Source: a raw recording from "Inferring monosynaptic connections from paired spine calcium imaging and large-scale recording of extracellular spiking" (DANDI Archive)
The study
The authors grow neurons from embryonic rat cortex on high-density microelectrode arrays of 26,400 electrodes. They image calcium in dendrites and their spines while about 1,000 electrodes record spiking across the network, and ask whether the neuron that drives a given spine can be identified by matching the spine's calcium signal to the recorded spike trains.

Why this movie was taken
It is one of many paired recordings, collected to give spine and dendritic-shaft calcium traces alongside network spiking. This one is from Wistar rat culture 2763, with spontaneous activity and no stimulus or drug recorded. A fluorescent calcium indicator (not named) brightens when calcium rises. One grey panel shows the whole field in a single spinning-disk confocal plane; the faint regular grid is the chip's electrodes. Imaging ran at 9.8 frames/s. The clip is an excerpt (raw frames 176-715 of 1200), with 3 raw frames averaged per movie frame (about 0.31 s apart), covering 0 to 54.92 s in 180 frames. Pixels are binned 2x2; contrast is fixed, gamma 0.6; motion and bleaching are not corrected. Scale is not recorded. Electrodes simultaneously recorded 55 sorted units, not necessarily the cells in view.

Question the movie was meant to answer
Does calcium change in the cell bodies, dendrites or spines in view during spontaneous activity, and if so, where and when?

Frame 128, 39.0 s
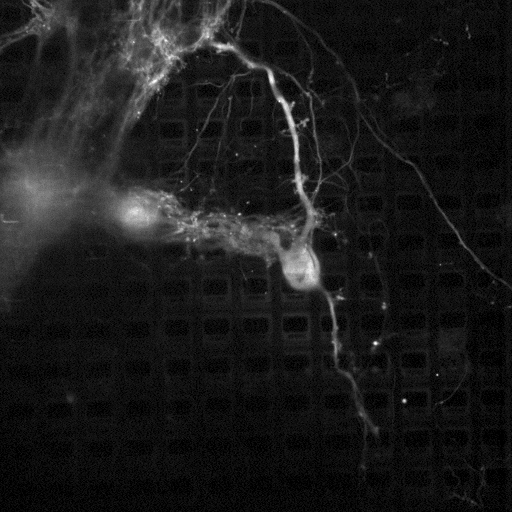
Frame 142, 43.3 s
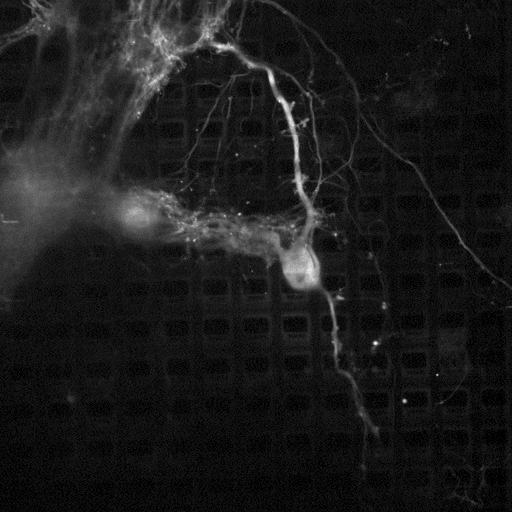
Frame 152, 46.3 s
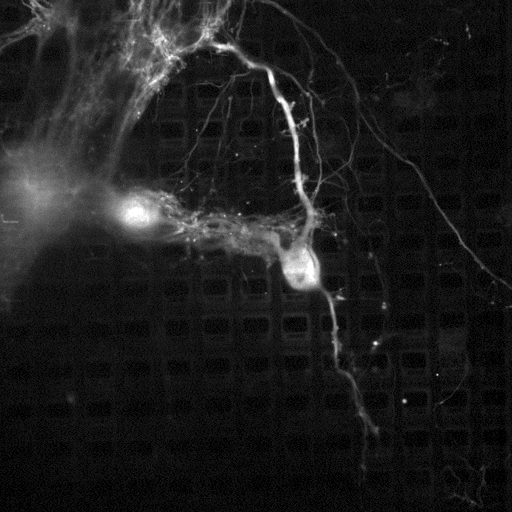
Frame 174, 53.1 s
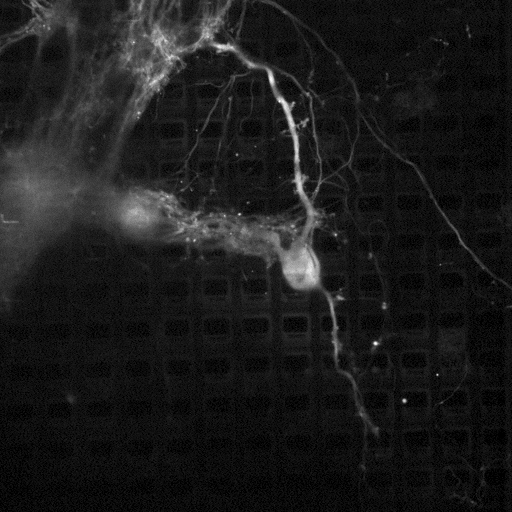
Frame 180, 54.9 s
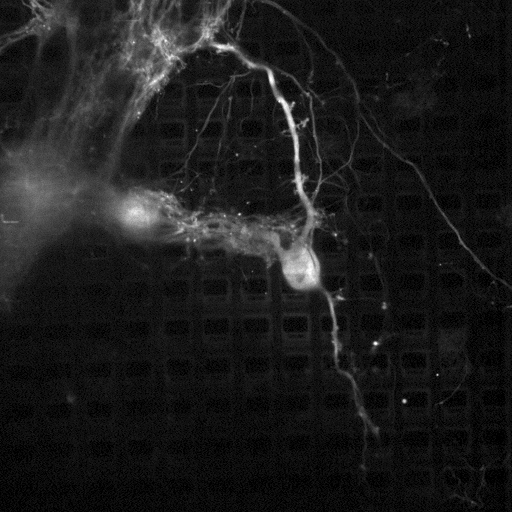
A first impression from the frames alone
Three distant spots on one neuron flash together for about one frame while the local bundle hardly responds. Frames: at 48.8 s the three spots each rise far more than nearby shaft; soma and dendrite rise by only about 5 percent of a burst, and bundle and second cell body hardly respond. The electrodes count 238 spikes near 48.6 s. Inference: an assembly mostly outside this view may have delivered synchronous, subthreshold input to spines on opposite sides of the cell. The inputs would differ from the bundle subgroup, so this one event could separate two input populations on the same neuron.

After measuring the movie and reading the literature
One network burst lights an unusual fibre set
In one of nine moments when the culture burst but this neuron stayed nearly quiet, a different set of fibres lit up and two small spots on the neuron flashed with them, which may be ordinary synaptic input arriving by another route.

What could not be tested comes first: no voltage, receptor block, unit-by-unit spikes or single raw frames were available, so synaptic origin, subthreshold input and separate presynaptic cells are inferences. The one available test of a driver went against it: outside frame 160, spots A and B do not follow the nearby bulb (r 0.06 and 0.15 over 61 active frames).

The flash itself is real. In frame 160 (48.8 s) three spots brighten by 108-172 raw units, 18-25% of a full burst, while soma and shaft rise by 3-4%. They are patches 4-5 px wide that leave 17-32% in the next frame, with no movement or saturation.

The first reader's frame was too narrow. The whole field holds 88 peaks in that frame, against a median of one. The strongest lie in the upper-left neurites, thin fibres light too, and the bundle, quiet on average, contains responding spots. Upper-left neurites respond in the other soma-quiet events as well, so the active assembly is partly in view and partly shared.

What survives is a change of route in one of nine soma-quiet events (five here, four in a second recording of the field). A and B reach 25% and 19% of full in this event and at most 8% and 6% in the other eight; the bulb (339,247) and the site (183,189) reach 91% and 42%, against at most 8% and 4%. This is not only because A and B were picked for being bright: when each event's three brightest sites on the cell are picked the same way, two of three are event-specific here and none of 24 in the others. C is not specific (7-14% in the other four events of this movie). The whole-field map correlates with the other eight at 0.06, against 0.61-0.75 among the rest, although the decaying second cell and the quiet bundle add to that gap. The cell's own overall map is not the outlier (0.31, range 0.08-0.46), its site count and spread are ordinary, and a whole-field pick of bright sites gives only one specific site.

Best reading: a burst recruiting a different fibre set (about 85%), with weak synaptic input at A and B (about 65%). Spine or bouton stays open: one confocal plane cannot separate a fibre touching the dendrite. Three-frame averaging limits 'together' to 0.31 s but cannot create the spots.

The source paper could not be read; its record makes spine-versus-shaft signals its material. Single-spine transients in culture (PMC6541874) and variable burst routes (PMC6554329) are known. New is one instance, in one neuron, of the two coinciding.

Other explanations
(1) Boutons touching the dendrite. FOR: thin fibres, including a beaded line (324,214)-(339,247), light in the same frame; A and B lie at the shaft edge, about 3 px or more from the brightest mean structure. AGAINST: neighbouring parts of the spine cluster rise with A. About 0.35 for at least one of A and B.
(2) Same inputs, chance release at A and B. FOR: one event; C and (293,180) shared with other events; A and B do not follow the bulb elsewhere. AGAINST: fibre sites at <=0.08 in eight events are at 0.42 and 0.91 here. About 0.2.
(3) Weak backpropagating spike. FOR: soma and shaft rise 3-4%. AGAINST: similar soma and shaft rises (2-5%) at 9.2, 15.0, 32.2 s leave A and B <=0.08. About 0.08.
(4) Noise, motion, focus. AGAINST: patches, residual next frame, no shift. <0.02.
(5) Averaging and excerpt. Three raw frames are averaged, so 'together' means within 0.31 s and order is unknown; averaging cannot create A or B but lowers their peaks. A single plane may make crossing fibre and dendrite look joined. The excerpt (540 of 1200 raw frames) may hide repeats.

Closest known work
Nearest: PMC6541874 (passages opened): rat hippocampal culture, GCaMP6f, spinning disk, calcium transients in single spines without dendrite rise. Same: local spots over a quiet shaft in culture. Differs: TTX, zero Mg, spontaneous release; here a network burst.
PMC11239177 (passages opened): spontaneous synaptic events in visual cortex, with different co-active groups on one dendrite. Differs: many events, in vivo, with patch clamp.
PMC6554329 (passages opened): cultured cortical bursts start at different sites with specific propagation. Differs: electrodes only, and bursts typically recruited the whole network.
PMC3269225 (passages opened): presynaptic photostimulation with spine calcium. Differs: evoked, slice.
PMC5430511 (search result only, not opened): HD-MEA with patch clamp to resolve inputs.
Left as new: only the single instance in which a differently routed burst coincides with two site-specific spots on a quiet neuron.

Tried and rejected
Noise, drift, saturation, repeats. Three-spot framing (88 peaks). More or hotter sites on this cell than in other soma-quiet events: no. My earlier cell-map argument (0.21-0.48 against 0.42-0.68 in five events): dropped, since over nine events the cell map is not the lowest. Selection bias as cause of A/B specificity: not supported (2 of 3 against 0 of 24). A/B driven by the bulb fibre: not supported. Spot decay against full bursts: uninformative, since bursts last longer.

